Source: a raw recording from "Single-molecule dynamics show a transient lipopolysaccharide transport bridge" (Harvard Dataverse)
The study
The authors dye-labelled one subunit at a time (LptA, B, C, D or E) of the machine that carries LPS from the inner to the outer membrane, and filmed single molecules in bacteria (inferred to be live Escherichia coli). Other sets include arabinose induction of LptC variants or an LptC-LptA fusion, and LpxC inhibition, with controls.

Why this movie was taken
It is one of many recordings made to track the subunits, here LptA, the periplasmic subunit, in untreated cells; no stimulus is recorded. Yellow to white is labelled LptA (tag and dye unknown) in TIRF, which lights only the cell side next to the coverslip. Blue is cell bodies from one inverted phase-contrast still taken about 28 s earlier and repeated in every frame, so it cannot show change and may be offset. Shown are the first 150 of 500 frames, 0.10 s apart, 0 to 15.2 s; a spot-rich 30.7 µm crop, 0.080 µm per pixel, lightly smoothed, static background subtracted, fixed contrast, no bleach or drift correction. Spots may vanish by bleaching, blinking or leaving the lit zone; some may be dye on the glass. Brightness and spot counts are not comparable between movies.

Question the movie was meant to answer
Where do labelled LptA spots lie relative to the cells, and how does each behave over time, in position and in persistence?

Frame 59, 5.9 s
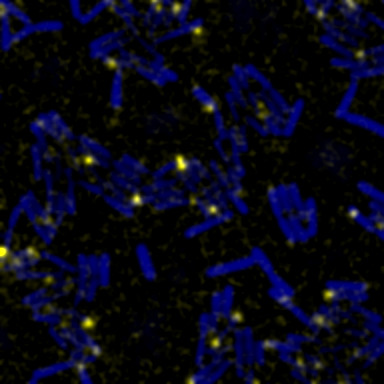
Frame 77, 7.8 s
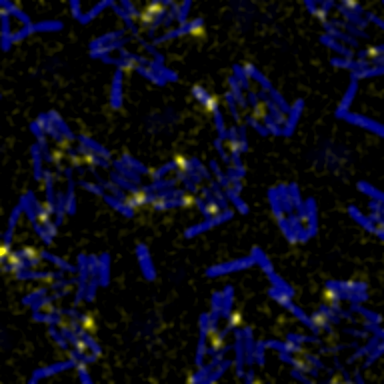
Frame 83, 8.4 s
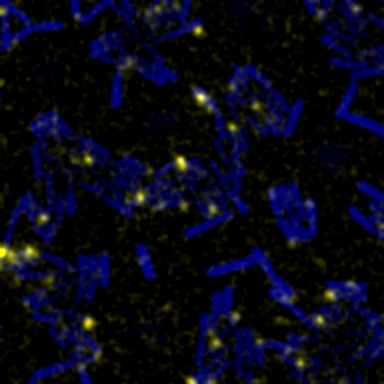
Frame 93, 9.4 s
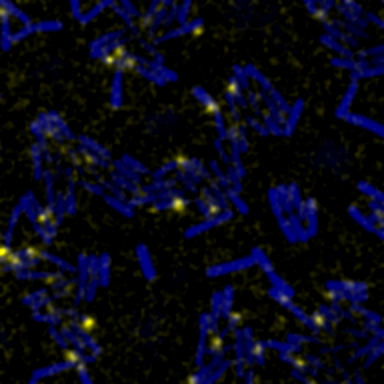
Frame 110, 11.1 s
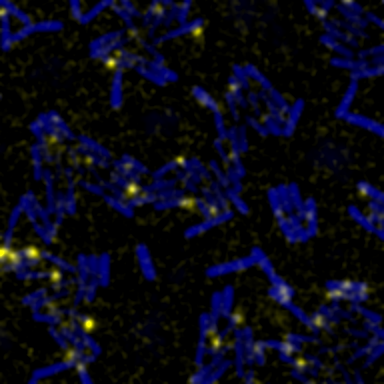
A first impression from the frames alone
Several long-lived LptA foci begin mid-movie while older ones disappear. Seen: one focus absent early is present from about 5.6 s to the end, another is seen from about 4.7 to 12.5 s, and a third from about 9 s onward, each holding position for seconds. A focus bright in this region at 0.4 to 1.8 s is meanwhile lost. Late onset cannot come from bleaching, so these may show new LptA capture followed by holds of 6 s or more. The notes follow mostly brief captures elsewhere. Inference: continuing turnover of bridges could produce this. Dark dyes switching on, dye landing on glass, or a local focus change are alternatives.

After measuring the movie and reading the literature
LptA spots switch on late; cause unsettled
In bacteria, still spots of a labelled lipopolysaccharide-transport protein keep switching on at fresh places on cells and lasting seconds while others vanish, but the movie cannot tell whether moving molecules have just been caught or resting molecules' dyes have just lit up.

LptA is a soluble periplasmic protein, so a free copy should blur in a 0.1 s exposure while one held in the envelope should form a sharp, still spot. The test that bears most directly on new capture did not support it, and the decisive controls, fixed cells and LptC or LptB depletion, are not in the set.

What is seen is solid. All three late spots are there. B is as dark as bare glass, switches on at frame 44 within two frames, holds 8.4 s and goes off in one frame. A starts at frame 53 and C at frame 90; both last to the end. Three older spots go out by frames 22, 30 and 72. The field does not drift and steady neighbours do not change. A alone has a weak glow beforehand. The behaviour is general in the movies counted: 26, 20, 11 and 10 late starts in four LptA movies, 67 of 67 on cells, so dye landing on glass is not the source. LptB does the same in its one movie. LptD gave too few clean spots to serve as a control.

The cause is unsettled. If a visibly moving LptA were caught, a bright spot should often be near the site just before. In 60 events it was not (p = 0.18), although the same test picked out synthetic captures and, correctly, not synthetic dye switching. Surrounding light did not measurably fall at onset. These results fit a dye waking on a still molecule, or a molecule that came too fast or from the unlit side. Against simple blinking, lost spots came back in place in 2 of 67 cases, no more than nearby points (36 of 527). I put capture at about 50% and dark dye at about 38%. That the held state is a full bridge is a further inference.

Processing cannot make the steps: the smoothing is spatial and the background static. It does matter elsewhere. The crop was chosen for being rich in spots, which inflates counts; clipping at zero hides dim moving molecules; smoothing lowers the apparent scatter; and showing 15 of 51 s cuts off long holds. Holds have a median of 2.5 s and 10 of 60 reach 6 s.

The source title already claims a transient bridge; the paper would not open. The nearest paper I opened, PMC11898776, cites it as single-molecule evidence for bridge formation but follows bulk LPS. What remains is a fair illustration of the study's own theme, with an onset mechanism these excerpts cannot decide.

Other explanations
1. A dye on an already still LptA leaves a dark state. About 38%. For: one-to-two-frame steps, no detectable arrival in a test that detects synthetic arrivals, no loss of surrounding light, flicker at C. Against: reappearance at the same site after loss is 2 of 67, not above the 36 of 527 control. That speaks only against repeated switching within seconds; a long first dark period remains possible. The LptD contrast that could have opposed this rival has too few spots and is withdrawn.
2. Nonspecific trapping or an aggregate in the envelope. About 6%. Not tested.
3. A still molecule enters the lit zone by cell or focus movement. About 4%. Against: no drift, steady neighbours. The weak prior glow at A (1 of 3) keeps it open there.
4. Dye landing on glass. About 2%. Against: 67 of 67 on cells.
For the losses, bleaching and release cannot be separated.

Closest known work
PMC10842706 (not openable; title from the record): same data, transient bridges. Whether onsets are shown is unknown.
Nearest paper opened: PMC11898776 (passages). Same: LPS transport in live E. coli; it cites the source as single-molecule detection of Lpt bridge formation and argues that bridge formation is spatially controlled. Differs: follows bulk LPS with labelled lectin and LptD-Halo localization, not single LptA onsets.
PMC12498426 (passages): cites the source only in its references; LptC structure and ATPase.
PMC10794137 (passages): bridge architecture and an antibiotic; no live kinetics in the passages read.
PMC7536177 (abstract only): second-scale blinking of a photoactivatable Janelia Fluor dye; a lead for rival 1 in another setting.
PMC8727689 (abstract only): Lpt complex stability depends on LPS, bulk assay.
Left as new: only the onset count and the negative approach test in these excerpts, not a biological finding.

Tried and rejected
Drift: 0 px in main, at most 1 px elsewhere. Focus: persistent neighbours steady. Glass: rejected, 67 of 67 on cells.
Approach of a mobile spot: negative (p = 0.18) although the same test detects synthetic captures with D 0.02-1 um2/s; counts against visible capture. The synthetic movers were always lit and bright, so the test flatters its own power.
Redistribution of surrounding light: a first difference (onset 1.27, offset 1.57) faded after removing the overall decline (0.08 and 0.19, overlapping intervals), and LptB shows the reverse order; not used.
Reappearance at the same site: 2 of 67 LptA, 3 of 33 LptB against 24 of 255 controls; no excess.
LptD as a negative control: withdrawn, 2 clean sites, 2-3 at lower thresholds.
LptB shows similar onsets with shorter holds (1 of 25 at least 6 s), so onset is not peculiar to LptA; contrast and noise differ, so durations are not compared.

